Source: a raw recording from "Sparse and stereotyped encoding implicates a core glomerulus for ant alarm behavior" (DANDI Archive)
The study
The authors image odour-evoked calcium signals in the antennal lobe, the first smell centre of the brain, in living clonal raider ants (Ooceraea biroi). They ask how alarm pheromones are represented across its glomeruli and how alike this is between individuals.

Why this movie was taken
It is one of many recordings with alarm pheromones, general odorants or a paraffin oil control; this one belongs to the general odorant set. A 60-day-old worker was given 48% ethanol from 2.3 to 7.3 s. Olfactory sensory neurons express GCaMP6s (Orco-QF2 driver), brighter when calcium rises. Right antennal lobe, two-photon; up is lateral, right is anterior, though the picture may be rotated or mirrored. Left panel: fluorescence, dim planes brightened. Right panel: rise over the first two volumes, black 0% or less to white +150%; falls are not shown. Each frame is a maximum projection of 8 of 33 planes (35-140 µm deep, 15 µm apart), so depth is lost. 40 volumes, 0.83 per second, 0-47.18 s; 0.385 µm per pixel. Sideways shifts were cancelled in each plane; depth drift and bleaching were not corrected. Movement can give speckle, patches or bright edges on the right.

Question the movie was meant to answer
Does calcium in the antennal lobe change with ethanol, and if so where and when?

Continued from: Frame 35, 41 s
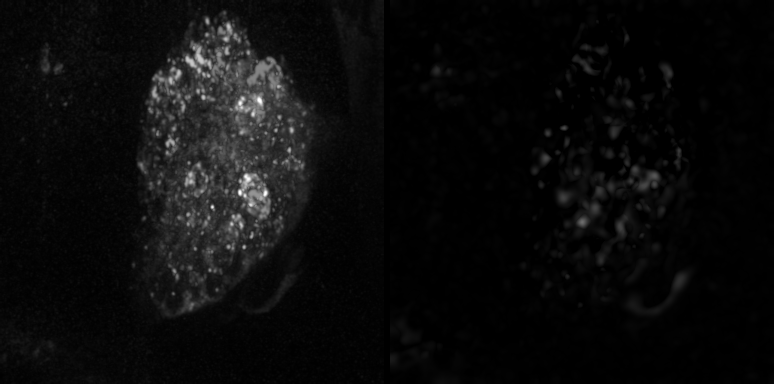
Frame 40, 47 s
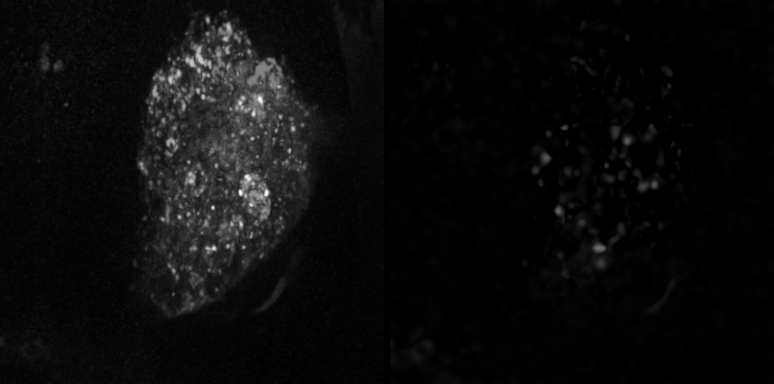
The lobe keeps moving in depth to the end of the recording, and the supposed medial input comes and goes with it some 40 s after the odour. The patch medial to the large bright glomerulus and its band return at 44 s with diffuse medial-end signal, nearly vanish at 45 s, and return more weakly at 46 s. The structure outside the lobe lengthens into a hook in those same two volumes and shortens between them. Bursts of receptor-neuron firing could flicker this fast, but would not reshape that structure; rhythmic pumping or muscle contraction, sampled once per volume, probably would. At 47 s a compact spot appears along the band, probably terminals entering the imaged planes.

Fluorescence has also sunk slowly, by about 15% across the lobe and 30% in the large bright glomerulus, through bleaching or drift, so small late rises could be hidden.

Overall, only the densely packed terminals at the lateral end rose during ethanol, peaked at its end, decayed gradually and stayed at baseline through these later movements. They are the probable ethanol input; the medial patch is mostly depth.

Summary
In the antennal lobe, Orco receptor-neuron axons from the antenna end in glomeruli. Odour-driven spikes let calcium into their terminals, which GCaMP6s reports, and the terminals then release transmitter onto local and projection neurons.

At 0 s the lobe showed granular neuropil with a few bright, ring-like glomeruli. It was already shifting in depth in the second baseline volume, before ethanol (2.3 s), and stepped sharply the other way at 5 s. Two candidate inputs appeared then. Densely packed terminals at the lateral end rose in a fixed, glomerulus-sized place, peaked at odour offset (about +42% at 7.3 s), fell to half by about 14 s and were back to baseline by 19 s. A patch medial to the large bright glomerulus also rose at 5-6 s, but it broke up at 7 s, peaked near 11 s and returned at 18, 22, 27, 30 and 44 s without odour, usually as the anatomy changed. Depth movement, perhaps from muscle or haemolymph pumping, explains that patch and most scattered signal; the lateral rise is probably calcium.

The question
Probably yes, but in few places. The terminals at the lateral end rise from about 5 s, peak at 7-8 s and decay over some 10 s. Their signal does not return when the lobe revisits a similar depth: at 18 s the rest of the lobe matches 5 s closely, the medial patch is nearly as bright as then, yet the lateral terminals are almost silent. They rise at the same time in a second ethanol trial of this ant. Displacement probably adds to the size of the rise, since the lobe was shifted throughout the response. The upper bright glomerulus is a weaker candidate: spots on its limbs rise from about 7 s and fade by 18 s here, and its whole rim brightens from about 5 to 8 s in the second trial, but here its shape changed too. The medial patch is not convincing. The large bright glomerulus never rises clearly. Decreases are not displayed, and bleaching could hide small late rises.

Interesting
1. The lateral terminals take about 6 s after offset to lose half their rise, although displacement may distort this figure. Ethanol may linger at the antenna, or receptor neurons may keep firing. Confidence is low to moderate. Repeated pulses of different lengths with a calcium-insensitive fluorophore, and recordings from single sensilla, would separate these.

2. Several glomeruli keep bright rims around dim cores, as at 0, 7 and 15 s. Receptor terminals may occupy the rim and leave the core to other neurites, as in most honeybee glomeruli (PMC3807565). Confidence is moderate, since projection and depth change alter the rings. High-resolution stacks with receptor and projection neurons labelled separately would test it.

3. A smooth, evenly filled patch beside the upper bright glomerulus (0, 24 and 47 s) contrasts with the granular neuropil. It may be a glomerulus with finer, denser terminals, or a bundle of incoming axons. Confidence is low; synaptic staining and axon tracing would distinguish these.

